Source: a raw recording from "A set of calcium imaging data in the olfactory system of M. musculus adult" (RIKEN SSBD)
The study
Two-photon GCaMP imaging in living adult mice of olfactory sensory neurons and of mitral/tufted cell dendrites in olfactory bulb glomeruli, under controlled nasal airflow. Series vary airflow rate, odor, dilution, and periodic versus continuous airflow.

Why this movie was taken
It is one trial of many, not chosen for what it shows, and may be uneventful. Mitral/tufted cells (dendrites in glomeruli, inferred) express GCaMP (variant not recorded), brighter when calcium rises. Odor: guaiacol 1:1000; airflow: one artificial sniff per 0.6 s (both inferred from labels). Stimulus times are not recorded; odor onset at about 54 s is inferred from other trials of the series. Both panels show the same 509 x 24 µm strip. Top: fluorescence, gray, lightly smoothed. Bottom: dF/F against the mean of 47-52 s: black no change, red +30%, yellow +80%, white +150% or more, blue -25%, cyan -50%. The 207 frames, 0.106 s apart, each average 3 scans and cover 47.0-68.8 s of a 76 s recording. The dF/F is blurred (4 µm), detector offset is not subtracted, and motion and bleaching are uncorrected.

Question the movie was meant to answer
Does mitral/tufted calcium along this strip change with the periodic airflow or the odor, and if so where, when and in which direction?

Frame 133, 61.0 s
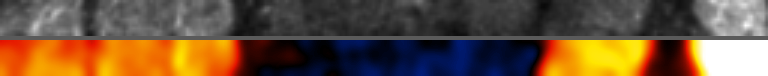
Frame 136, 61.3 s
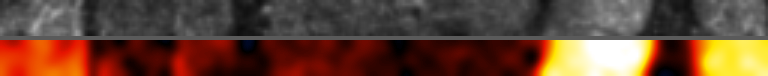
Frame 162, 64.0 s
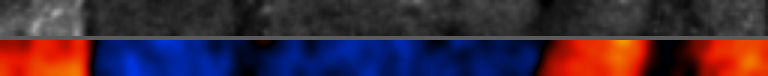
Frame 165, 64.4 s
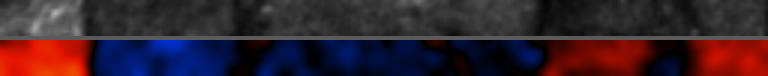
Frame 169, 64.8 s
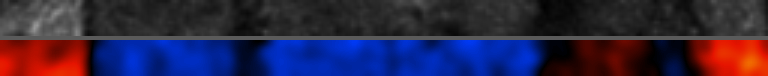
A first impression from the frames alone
The end glomerulus skips a sniff, then restarts about half a cycle later and fades in steps while its partner declines smoothly. Seen: at 61.3 s the end glomerulus is falling when a burst is due, while its partner reaches about 140% on schedule. The end one bursts again to at least 150% by 61.8 s, then crests at about 110% (62.8 s), 65% (63.4 s) and 40% (64.0, 64.6 and 65.2 s). These crests come about 0.3 s later in the cycle than the odor bursts, and its partner shows only small ones. Two channels that switched on together thus leave the response by different routes. Established: in other work, odor latency and phase depend on concentration. Inference: falling concentration could delay threshold crossing, an off-response or rebound excitation could create a new phase, or the late burst could be an exhalation-like desorption of guaiacol.

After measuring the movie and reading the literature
After odor, one glomerulus pulses off-beat
When the smell appeared to end, one small signalling unit in a mouse's smell centre missed a single sniff, then fired six mostly weakening pulses, five of them about half a sniff later in the cycle than before and all strongest in or near one small patch, while nearby units kept the regular sniff rhythm.

First, what could not be tested: no second movie was offered, and no airflow, valve, dilution or cell-identity data exist. Everything below is one glomerulus in one trial, with odor offset inferred from signals; cause is inference.

Under a periodic artificial airflow, three glomeruli on this strip fired large calcium bursts every 0.6 s while guaiacol was apparently present (about 55 to 61 s). They left the response differently. The second glomerulus decayed at once. The end glomerulus missed the sniff due at 61.2 s and then fired six more times, peaking at 61.97, 62.81, 63.40, about 64.0, 64.64 and 65.24 s.

The first reader's description is largely real. Central tuft A kept one peak per sniff and serves as a clock. End-glomerulus peaks followed it by 419-520 ms in 9 of 9 odor bursts and by 187-241 ms in 5 of 5 bursts from 62.8 s, without overlap. The first late burst, at 613 ms, is not in that phase, so "restarts half a cycle later" holds for 5 of 6. Correcting for calcium decay leaves a shift of about 290 ms, and the late phase is not the pre-odor phase.

The partner is not simply smooth: it takes an on-time sniff at 61.2 s and then carries small, irregular late crests. The bursts also favour a patch about 6 by 5 um. Chosen on crest 1 alone, it took 1.69-2.05 times the glomerular mean at 5 of 5 later crests, against 1.23-1.44 in 25 unclipped odor frames; its rise ranked at 98% or above in 4 of 5. This is enrichment, since the rest also rises. That a subset of dendrites causes it is inference.

Averaging of three scans, excerpting and display clipping treat regions alike or were avoided, so they are unlikely to create the shift; local motion at the end glomerulus could not be measured.

The best-supported account is fading odor drive expressed by a delayed component (about 45%). Against it, the lag jumps and stays level, and the skip precedes a large, long burst. Rebound or intrinsic bursting (22%) fits the skip; guaiacol desorbing in the opposite half-cycle (23%) fits the stable phase. None can be chosen firmly.

The nearest paper opened, PMC5890244, shows diverse sister-cell timing and concentration-dependent latency at odor onset. What is left as new is the half-cycle jump after odor and its patch enrichment. The likely source, Iwata et al. 2017, was not readable, so whether it plots this is unknown.

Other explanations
(1) Rebound or off-type excitation, or intrinsic theta bursting (e.g. external tufted cells), about 22%. For: skip, then large long burst; B rebounds at 61.3 s; patch. Against: five crests stay locked to the clock at about one per sniff, and the partner has a late phase. 
(2) Guaiacol desorbing and reaching the epithelium in the opposite half of the artificial cycle, about 23%. For: stable, near-opposite lag, partly shared by two glomeruli. Against: the second glomerulus has no clear late bursts (about 0.11 from 61.9 s), though it may be less sensitive or inhibited; a peripheral cause does not by itself predict a patch. 
(3) Return to pre-odor airflow rhythm, about 5%: 177 ms from the pre-odor phase and far larger amplitude. 
(4) Artefact (airflow timing change, local motion, saturation, decay), about 5%: A and B keep time, frames are unclipped, decay correction leaves the shift.

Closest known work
Nearest opened: PMC5890244 (passages). Sister M/T cells of the M72 glomerulus respond with diverse timing to most ligands, and onset latency falls as concentration rises. Same: diversity within a glomerulus, concentration-dependent timing. Differs: spikes on the first sniff after onset. Left as new: the post-odor half-cycle jump and patch enrichment, in one glomerulus of one trial. 
PMC6397952 (passages): some M/T cells respond to concentration decrements. Differs: spike count per sniff; no half-cycle change in passages seen. 
PMC4672005 (passages): delayed M/T responses at lower concentration; not post-odor imaging. 
PMC6597857 (passages): artificial inhalation, two-photon, late-phase responses in some M/T cells; washout not described in passages seen. 
PMC8059884 (passages): glutamate signals sometimes return slowly after odor; no phase shift in passages seen. 
PMC3610170 (passages): offset responses can come from sniff bursts; here airflow is artificial and the clock steady. 
PMC3761593 (odor afterimage): not in the open collection. 
PMC4208450, PMC3626767 (retronasal): openings only.

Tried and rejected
Tests that could not be run: repeat in other movies, airflow and valve alignment, dilution series, cell identity. 
Could processing produce it? Averaging 3 scans gives 0.106 s bins, 5.7 per sniff; this blurs timing but treats all regions and times alike, so it cannot by itself move one region by 0.29 s while A and B stay. The 47-68.8 s excerpt includes the whole event but omits the last 7 s. Clipping affects the odor peaks only; clipped frames were left out of the patch test. dF/F blur and scale were avoided. A single optical plane and 24 um strip may cut off other active dendrites, and out-of-plane signal could place the patch. 
Rejected: saturation after 61 s; slow decay; sniff-timing change; return to pre-odor phase. 
Measurements against my reading: first late burst not in late phase, 613 ms; crest at 64.0 s weak and its patch rise only 84th percentile; patch share in frames between crests falls to 1.39, inside the odor range; one odor-decay increment has patch share 1.68 and only two rising odor steps are unclipped (0.93, 1.19), so the odor reference is mainly decay and trough frames; partner crests irregular; fit over 61.4-63.2 s uninformative, -171 +/- 263 ms; unclipped trough map still correlates 0.58-0.63 with crest maps, so patterns overlap; crests 5 and 6 are not smaller than crest 4 (0.178, 0.175 vs 0.167), so the fade is not strictly monotonic; registration failed for left and right windows. 
Searches gave no match for the source or the switch.

